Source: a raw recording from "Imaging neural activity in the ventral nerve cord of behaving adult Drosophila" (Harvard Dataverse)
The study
The authors open the dorsal thorax of adult female flies, leaving the legs free, and image nerve cord neurons by two-photon microscopy while the tethered fly behaves on an air-supported ball.

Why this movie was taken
It is one whole trial of many recorded to assess Moonwalker Descending Neurons (MDNs), whose artificial activation was already known to make flies walk backwards but whose natural activity was unknown. Left: x-z cross-section of the neck connective, cutting axons; spots are not individually identified and may include other axons. Cyan is GCaMP6s (calcium), red is tdTomato (activity-independent), white is both; cyan rising relative to red reports calcium, while changes shared by both suggest tissue motion. 0.145 µm/px horizontally; vertical is depth, scale unknown. Means of 2 scans, smoothed, not motion-corrected. Right: infrared side view, one snapshot per frame, so steps and walking direction are not resolved; yellow tint marks pixels that moved; black where video is missing. 300 frames, 0.821 s apart, 0-245.4 s. No air puff detected; no control group.

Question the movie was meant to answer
How, if at all, does calcium in these axons relate to the fly's spontaneous movements?

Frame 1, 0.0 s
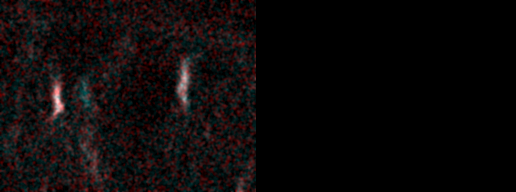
Moonwalker Descending Neurons carry commands from the brain to the leg circuits of the nerve cord. Other work describes two per brain side, with axons running down the neck connective, and shows that driving them artificially makes a fly walk backward. When such an axon fires, spikes open voltage-gated calcium channels, and calcium bound by GCaMP6s raises its fluorescence within a fraction of a second and lets it fall over a second or so. At one frame per 0.8 s, the trial can reveal bouts of activity, not single spikes. It asks whether these axons are recruited when the fly moves of its own accord, with tdTomato as the check for tissue shifting in the neck.

The connective here holds two strongly labelled axon profiles roughly 18 µm apart, probably on opposite sides of the midline; their stretch along depth probably owes much to poorer optical resolution in that direction. One is dominated by tdTomato, consistent with low resting calcium, while the other has more balanced signals. A dim, GCaMP-weighted profile beside the first may be another axon. These differences could equally reflect unequal expression, so activity can be judged only against each axon's own later baseline. The fly's behaviour is unknown, because video is missing.

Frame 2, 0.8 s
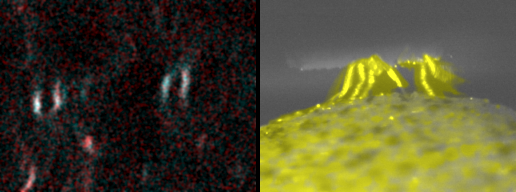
The fly is probably moving its legs and turning the ball: movement marks cover the legs and much of the ball, though this first video frame has no earlier one to compare with. Its direction is unresolved.

Inside the neck, each bright axon profile now has a partner displaced about 3 µm the same way on both sides. This matching offset suggests that the connective shifted between the two averaged scans, so each axon was probably recorded twice. Leg and body movements could have pulled on it. Other work describes two MDNs per side, so a second pair of axons entering the plane remains possible.

The displaced profiles carry more GCaMP6s relative to tdTomato than their partners. If they are the same axons, calcium may have started rising on both sides around movement, but a depth change or different axons could mimic this. A sustained rise in the ratio would be stronger evidence.

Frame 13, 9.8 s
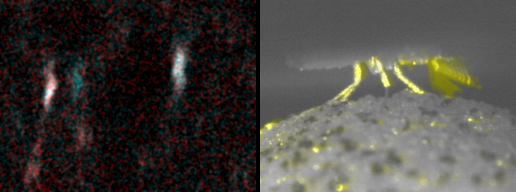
Both strongly labelled axons hold raised calcium for about 7 s, probably from sustained spiking, and then lose it as the fly slows. GCaMP6s relative to tdTomato roughly doubles from its first value by 1.6 to 2.5 s on both sides, stays high through 8.2 s, and falls over the last two frames to 9.8 s. This supports the earlier hint of a rise, although the starting state was seen only once.

The fly alternates between bouts that turn the ball and pauses in which only its legs shift. Movement marks spread over the ball at 4.1 to 8.2 s but nearly vanish from it at 2.5 and 9.8 s. Calcium is high in the first pause and falling in the second, so it does not simply follow ball movement. At 9.8 s the legs at one end still change position strongly, which could be grooming or repositioning; walking direction is unresolved.

Both axons appear doubled at 6.6 and 8.2 s and single in both pauses, so doubling is probably displacement between scans rather than a second pair of axons. The dim neighbour shifts with its axon, supporting a separate axon, and its GCaMP6s brightens several-fold around 2.5 to 5 s while its faint tdTomato barely changes, probably its own calcium transient.

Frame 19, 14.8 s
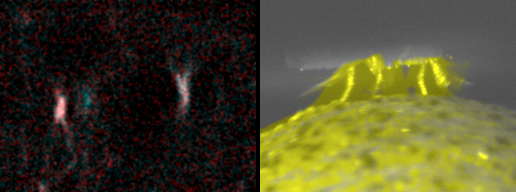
The fly settles into a real pause and then launches a vigorous bout. Only the legs at one end still move at 10.7 s; all visible legs and the ball are nearly still from 11.5 to 13.1 s, before leg and ball movement returns at 14.0 s and intensifies at 14.8 s.

During the pause, GCaMP6s falls relative to tdTomato in both bright axons, leaving them most tdTomato-weighted around 12.3 to 13.1 s. A bilateral decline over a few seconds fits calcium being cleared after earlier activity, so the balanced signal I treated as possible resting expression in the second axon may have been partly elevated. Slow drift of the imaging plane remains an alternative, because faint neighbouring profiles also come and go.

As movement resumes, GCaMP6s recovers slightly at most. Both axons and the dim neighbour shift together along depth by 14.8 s, and the second axon splits, fitting neck displacement. A calcium rise with this bout is not yet established.

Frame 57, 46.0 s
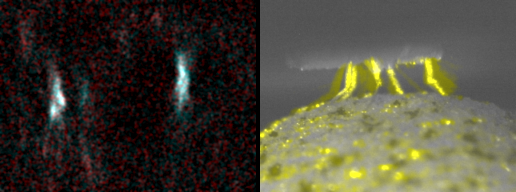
Both strongly labelled axons now rise and fall together in calcium. GCaMP6s is low relative to tdTomato at 19.7 s, climbs about threefold on both sides by 21.3 s and stays high at 25.4 and 30.4 s, is low again at 35.3 s, then is high at 41.0 and 46.0 s. The likely cause is two bouts of spiking in a shared descending command, with calcium cleared between them.

Displacement alone explains this poorly. The neck twists strongly at 21.3 s as calcium rises, but the high ratio outlasts that by many seconds. The axons appear doubled in both low and high states, and both copies carry similar ratios. Faint tdTomato-weighted profiles nearby do not brighten in GCaMP6s with them.

Ball movement alone does not predict it. The ball is strongly motion-blurred at 35.3 s, when calcium is low, but moves less at 25.4 and 46.0 s, when calcium is high and the legs still change position. The second rise starts at 39.4 s as ball movement briefly eases, whereas the first begins within ongoing movement. The axons may therefore follow a particular action, possibly backward stepping, rather than movement in general, but direction remains unresolved.

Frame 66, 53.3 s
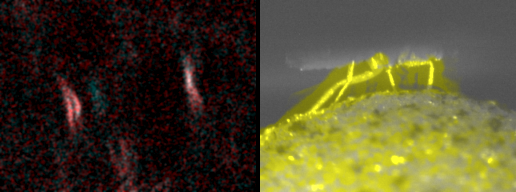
The shared calcium signal clears from both strongly labelled axons. GCaMP6s stays high relative to tdTomato through 49.2 s, is lower by 50.9 s, and leaves both axons tdTomato-weighted at 52.5 and 53.3 s. A fall over about 3 s suits a drop in spiking followed by calcium clearance and slow GCaMP6s unbinding. One axon looks lower first, but it has tended to be tdTomato-weighted, so unequal expression could explain that lead.

Two deeper tdTomato-weighted profiles appear at 48.4 and 49.2 s, while the main axons are still high. They are probably other, low-calcium axons brought into the plane by tissue movement. Meanwhile the dim neighbour stays GCaMP-weighted as the main axons fall. Both observations argue against a field-wide colour change.

The fly keeps moving its legs throughout, and ball movement is extensive both at 47.6 s, with calcium high, and at 53.3 s, with it low. The axons therefore do not simply track movement; what distinguishes these actions remains unresolved.

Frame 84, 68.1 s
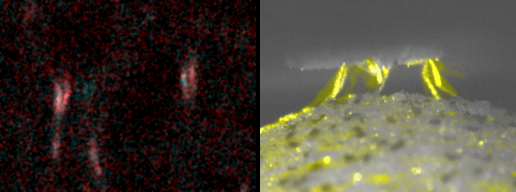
The fly keeps stepping or repositioning its legs without recruiting these axons strongly. Its legs change position throughout 53.3 to 68.1 s and the ball moves through most of it, yet both axons stay low in calcium and are most tdTomato-weighted from about 60.7 to 67.3 s. This strengthens the case that general leg movement is not sufficient to engage them; the fly may be performing a different action from that in the high-calcium bouts, perhaps forward walking, but direction is unresolved.

The second axon keeps a slightly higher ratio than the first until about 56 s, a small offset that also holds when calcium is high, so unequal expression explains it better than a slower decline.

The neck keeps shifting: both axons dim and split at 60.7 s, and deeper profiles come and go, so brightness alone is unreliable here. At 68.1 s GCaMP6s is slightly higher in both axons, by about half, as ball movement lessens, still a small change beside the earlier bouts.

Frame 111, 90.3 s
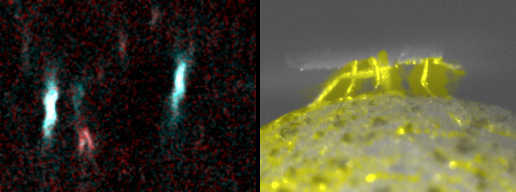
Both strongly labelled axons begin a strong burst while the fly stands still, so this calcium rise precedes movement. Ball and legs stop by 87.0 s and stay nearly motionless through 88.6 s, yet GCaMP6s relative to tdTomato climbs on both sides from clearly tdTomato-weighted at 85.4 s to GCaMP-weighted at 87.8 and 88.6 s. The fly moves again at 89.5 s, when the ratio peaks, and it is still high at 90.3 s. A shared descending drive probably builds before the next action, perhaps backward stepping; its direction, or any unseen tensing of the legs, is unresolved.

Tissue motion cannot easily explain this: the axons stay single and in place during the pause, and a deeper profile remains tdTomato-weighted at 90.3 s. The dim neighbour's GCaMP6s also brightens briefly at 88.6 s.

An equally clear burst came earlier, during movement. Both axons jump from tdTomato-weighted at 68.1 s to GCaMP-weighted at 68.9 s as ball movement eases and returns, peak near 70.6 s in both copies of the doubled first axon, and are low by 76 s. They stay mostly low while the ball moves extensively, apart from a small shared bump near 82.9 s.

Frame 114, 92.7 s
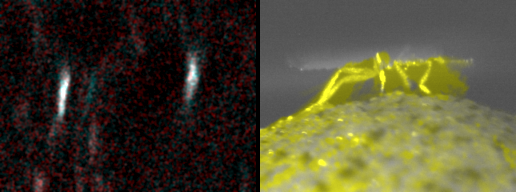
The burst in both strongly labelled axons lasts about 1.6 s beyond the last note, then starts to subside on both sides. GCaMP6s still outweighs tdTomato at 91.1 and 91.9 s, but by 92.7 s the two are nearly balanced. Spiking has probably slowed or stopped, so calcium is being pumped out and GCaMP6s is releasing it. The ratio has not returned to the tdTomato-weighted low seen at 78.8 s, and one frame cannot show whether the fall will continue.

Tissue motion is strong but does not explain the high calcium: both axons split by a similar 2 to 2.5 µm at 91.9 s, and every copy stays GCaMP-weighted. The dim neighbour also keeps its GCaMP weighting as the main axons fall.

The fly keeps moving its legs throughout, and the ball still moves at 92.7 s. Calcium therefore eases before movement stops, perhaps because the fly changes action or because a brief command has ended; walking direction remains unresolved.

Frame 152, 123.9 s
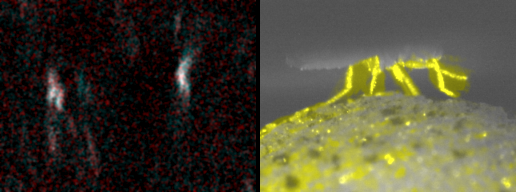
Both strongly labelled axons fire two further shared bursts, probably from a common descending drive. The previous burst has cleared by 96.0 s, with both axons tdTomato-weighted. GCaMP6s then strongly outweighs tdTomato on both sides at 98.5 s, peaks at 99.3 to 100.1 s, comparable to the strongest bursts so far, and stays high through 103.4 s. It dips at 105 to 106 s, with the first axon clearly tdTomato-weighted, and rises again to a second peak at 108.3 to 110.0 s. By 113.3 s both axons are low, and they remain so to 120.6 s, so spiking has probably dropped and calcium has been cleared within 3 to 4 s. A slow bilateral recovery reaches near balance at 123.9 s.

Tissue motion cannot produce these cycles: both copies of each doubled axon are GCaMP-weighted at 99.3 and 103.4 s, while a deeper profile is strongly tdTomato-weighted at 103.4 s.

The fly's legs change position throughout. Ball movement eases somewhat at 97.7 s and more clearly around 105.9 to 107.5 s, just as each burst begins, but it is extensive both in the bursts and at 113.3 and 119.0 s, with calcium low. Recruitment thus depends on something other than moving itself, possibly a change of walking direction, which these snapshots cannot resolve.

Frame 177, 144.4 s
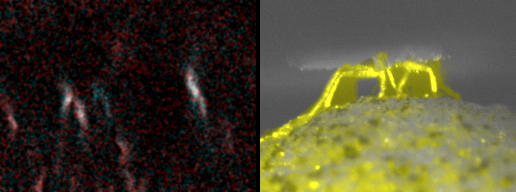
Both strongly labelled axons probably fire another shared burst after a long quiet spell, and it begins around a pause. The recovery seen at 123.9 s peaks within a second, at 124.7 s, as a moderate bout; it is still raised at 125.6 s, when the ball stops and only the legs at one end move strongly, and it is gone by 129.7 s. Both axons then stay tdTomato-weighted, lowest at 136 to 138 s. As legs and ball come almost to rest at 138.7 s, GCaMP6s starts to rise on both sides; it strongly outweighs tdTomato from 141.2 to 142.8 s, after movement has resumed, and is falling by 143.6 to 144.4 s, as expected if spiking has dropped and calcium is being cleared.

Displacement does not explain this, because both copies of the doubled first axon are low at 130.5 s and high at 141.2 s. The dim neighbour stays GCaMP-weighted but faint.

As at 87 s, calcium begins to climb while the fly is nearly still and grows strong as it moves off, so recruitment may accompany a new action. The lull at 131.3 s has no such rise, however. The ball is motion-blurred at 134.6 s with calcium low and again at 141.2 s with it high, which weakens my suggestion of slower stepping; direction remains a candidate.

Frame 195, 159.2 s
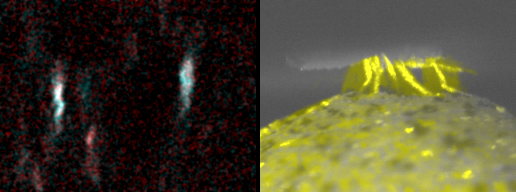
Both strongly labelled axons are recruited again, probably by a new shared burst of spiking. The previous burst clears to tdTomato-weighted by 145.3 s, and a separate, brief rise at 146.9 s, present in both copies of each doubled axon, suggests another short spell of firing. Calcium then declines in both axons together to a low by 154.3 s and stays there to 157.6 s. By 158.4 s the ratio is rising on both sides, and at 159.2 s GCaMP6s clearly outweighs tdTomato, a doubling within 1.6 s.

A deeper profile remains tdTomato-weighted at 159.2 s and the dim neighbour stays faint, so neither displacement nor a field-wide colour change readily explains the rise.

The fly turns the ball extensively from 154.3 to 156.8 s with calcium low. Ball movement eases by about half at 158.4 s, exactly as calcium starts up, and returns at 159.2 s with the legs drawn closer together. The burst therefore begins around a brief slowing, perhaps as the fly switches action, but a reversal of walking direction cannot be confirmed. Slowing alone is not enough: the fly is almost still at 151.0 s and no burst follows.

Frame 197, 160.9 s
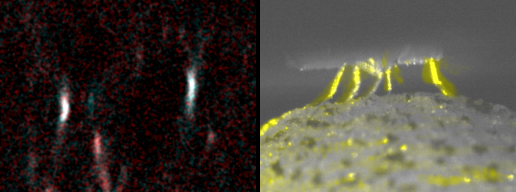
The burst in both strongly labelled axons is brief: spiking has probably dropped, and calcium is starting to clear. GCaMP6s still modestly outweighs tdTomato on both sides at 160.0 s, but by 160.9 s the first axon is nearly balanced, with a slight tdTomato weighting in its core, and the second is only weakly GCaMP-weighted. Neither has returned to the low seen at 156.8 s.

The fly's ball movement eases at the same time. Movement marks on the ball already thin out at 160.0 s and are sparser at 160.9 s, while the legs, now spread apart again, keep changing position. Calcium may therefore be fading as a walking action ends, with slow GCaMP6s unbinding delaying its fall, but one such coincidence does not establish a link.

The connective also shifts sideways by just under 1 µm and along depth, carrying the axons with it. A deeper profile stays tdTomato-weighted and looks brighter, as expected from a change of plane, so part of the small ratio fall could also come from displacement.

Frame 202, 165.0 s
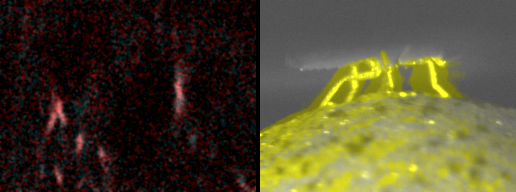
Both strongly labelled axons have probably fallen quiet, and their calcium clears while the fly walks or steps vigorously. The first axon is tdTomato-weighted at 161.7 s while the second is about balanced, the same small offset between them that holds at high calcium, so unequal expression explains it better than a lead. Both are low by 162.5 s and clearly tdTomato-weighted at 164.1 and 165.0 s.

Neck displacement dims both labels and splits each axon by about 3 µm at 163.3 s, but every copy is tdTomato-weighted. The faint neighbour keeps a weak GCaMP weighting, so the ratio fall probably reflects calcium rather than tissue motion alone.

Ball movement, sparse at 160.9 s, is extensive again by 161.7 s, and the legs change position in every view. Calcium therefore keeps falling as movement resumes, which weakens my suggestion that it faded because walking ended. A change of action, perhaps to forward walking, fits better, but direction remains unresolved.

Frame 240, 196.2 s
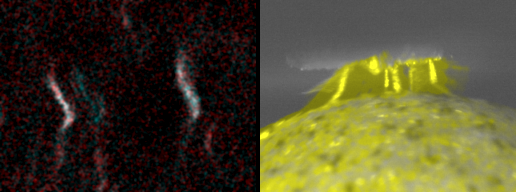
Both strongly labelled axons end their longest quiet spell and are probably recruited together by two bouts of spiking. Apart from a slight shared rise at 168.3 s, they stay tdTomato-weighted from 165.0 to 183.8 s, most strongly around 175 to 178 s. A modest bout then climbs in both axons to a peak at 187.1 s and is gone by 192.9 s. The second comes faster: the ratio more than doubles between 193.7 and 195.3 s, leaving the first axon close to balanced and the second GCaMP-weighted, and is easing slightly by 196.2 s.

The connective also shifts, and the axons appear longer and bent at 196.2 s, but deeper profiles stay tdTomato-weighted, so displacement alone is unlikely to produce the bilateral rise. The dim neighbour is bent in the same way, as expected if the whole connective moved.

The fly moves its legs and the ball throughout, including the whole spell of lowest calcium, which is the strongest evidence so far that ongoing movement does not suffice for recruitment. Ball movement eases at 193.7 s, just before the second rise, but not clearly before the first. A switch of action, possibly to backward walking, remains plausible but unresolved.

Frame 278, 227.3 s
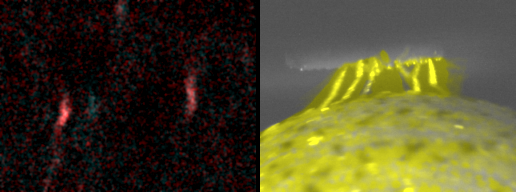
Both strongly labelled axons probably fire one more brief burst between two quiet periods. The recruitment at 196.2 s falls quickly to a low plateau that is largely over by 201.1 s; both axons are strongly tdTomato-weighted at 206.8 s. The ratio starts up at 209.3 to 210.1 s, and at 211.7 s GCaMP6s outweighs tdTomato on both sides. It falls by 216.7 s and leaves both axons low at 222.4 and 227.3 s. The rise takes about 3 s and the fall about 5 s, as expected if spiking switches on and off and calcium is then cleared.

Doubling alone does not explain the rise: both axons are split at 201.1 s with low calcium and again at 210.9 and 211.7 s with high calcium. At 210.9 s one copy of each axon is more GCaMP-weighted than the other, fitting calcium that climbs between the two scans. No clear deeper profile is available as a reference at the peak, however.

The fly's ball movement eases at 210.1 s, just before the steepest rise, and is extensive in the burst, resembling the onsets after the lulls at 87 and 138.7 s. Restarting or switching action may therefore recruit these axons, although the 14.8 s restart did not clearly do so. By 227.3 s the ball is motion-blurred with calcium low, so walking itself is again not sufficient; direction remains unresolved.

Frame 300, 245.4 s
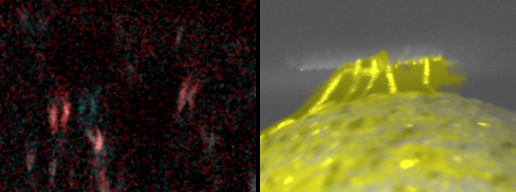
Both strongly labelled axons probably fire one last brief, weak shared burst. They are tdTomato-weighted from 230.6 to 234.7 s, rise abruptly on both sides at 235.5 s, and are low again by 238.8 s. At 236.4 s the second axon is nearly balanced while the first is already falling. Calcium thus rises within about 1 s and clears within about 3 s. A small recovery at 242.1 s is no larger than earlier fluctuations, and by 245.4 s every copy of the doubled axons is low.

The dim neighbour is clearer at 242.1 s than in the burst, so its signal does not track the main axons closely here. At 245.4 s it doubles alongside the first axon, as expected if the connective moved between scans.

The fly's legs and ball keep moving, and no lull precedes this burst, unlike those at 87, 138.7 and 210.1 s. The ball is sharp in the burst and blurred at 233.1 and 239.7 s, suggesting slower or reversing walking, although the 141.2 s burst came with a blurred ball. Over the trial, shared bursts punctuate movement rather than track it; testing for backward walking needs ball velocity.

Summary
Moonwalker Descending Neurons carry brain commands through the neck to leg circuits, and driving them artificially makes flies walk backward. Spiking admits calcium, which raises GCaMP6s relative to tdTomato. Here two strongly labelled axons about 18 µm apart, probably one on each side of the midline and probably MDNs, rise and fall almost in unison (correlation 0.97, no lag between frames). They are high at 1.6-8 s, 21-30 s and 40-49 s and low at 15-20 and 32-39 s, then very low at about 60-67 s. Strong bursts follow at 69-72, 88-92, 98-103 and 107-110 s, with a moderate one at 124-126 s. Later bursts at 141-143, 147 (small), 159-161, 187 (small), 195 (modest), 211-213 and 235 s (weak) are separated by quiet spells, notably 163-184 s. Calcium usually rises within 1-3 s and clears within 3-5 s, fitting spiking followed by clearance. The connective shifts repeatedly, often doubling the axons, but copies usually share similar ratios and deeper profiles stay tdTomato-weighted in high and low states alike, so displacement alone cannot explain the shared bursts.

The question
The movie answers this partly. Moving is not sufficient: legs and ball move extensively with calcium high at 99, 103 and 141 s, and low at 79, 113, 119, 175 and 245 s. Nor is visible movement required: at 87.0-88.6 s the fly is still while calcium climbs from low to GCaMP-weighted on both sides, and it moves only at 89.5 s, so here calcium leads. A second trial of this fly shows the same order once, and in a trial of another fly two of three labelled profiles are higher at rest than in movement. Across this trial calcium is slightly higher after reduced ball movement, and 9 of the 15 steepest rises begin within about two frames of a clear easing of the ball. Stillness is not sufficient either: calcium falls in the pause at 11-13 s and no burst follows those at 131 and 151 s. Other imaging found sustained MDN calcium during backward walking (PMC7710706), so switching into backward steps fits, but snapshots hide walking direction. Axons are not individually identified, and no perturbation tests cause.

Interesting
First, the two axons burst together at a nearly constant ratio to each other, so the second's GCaMP weighting looks like a fixed offset, perhaps expression, rather than later firing. Shared brain input could synchronise them, and so could gap junctions, which let adult MDNs fire together in other work (PMC13001486, a preprint). I am confident of the synchrony, not of its cause. Blocking the gap junction protein while imaging both axons would separate the two.

Second, bursts tend to begin around lulls in ball movement, and one plainly starts in a standstill. These axons might carry a command that builds before the fly restarts or reverses. Confidence is moderate for the association, low for the meaning: the rises at 21 and 235 s had no lull. Spontaneous backward walking is infrequent and brief in similar preparations (PMC9605690), which suits the brief bursts here. Aligning calcium to ball velocity across many trials and flies would test this.

Third, the dim neighbour stays GCaMP-weighted in high and low states, flares several-fold at about 2.5-5 s, brightens at 88.6 s and follows the main axons only loosely. It could be a partly independent axon with little tdTomato, but its tdTomato is too faint to rule out movement in and out of the plane. That it is separate is likely; its activity is uncertain. Tracing it, and imaging it with motion correction, would distinguish these.

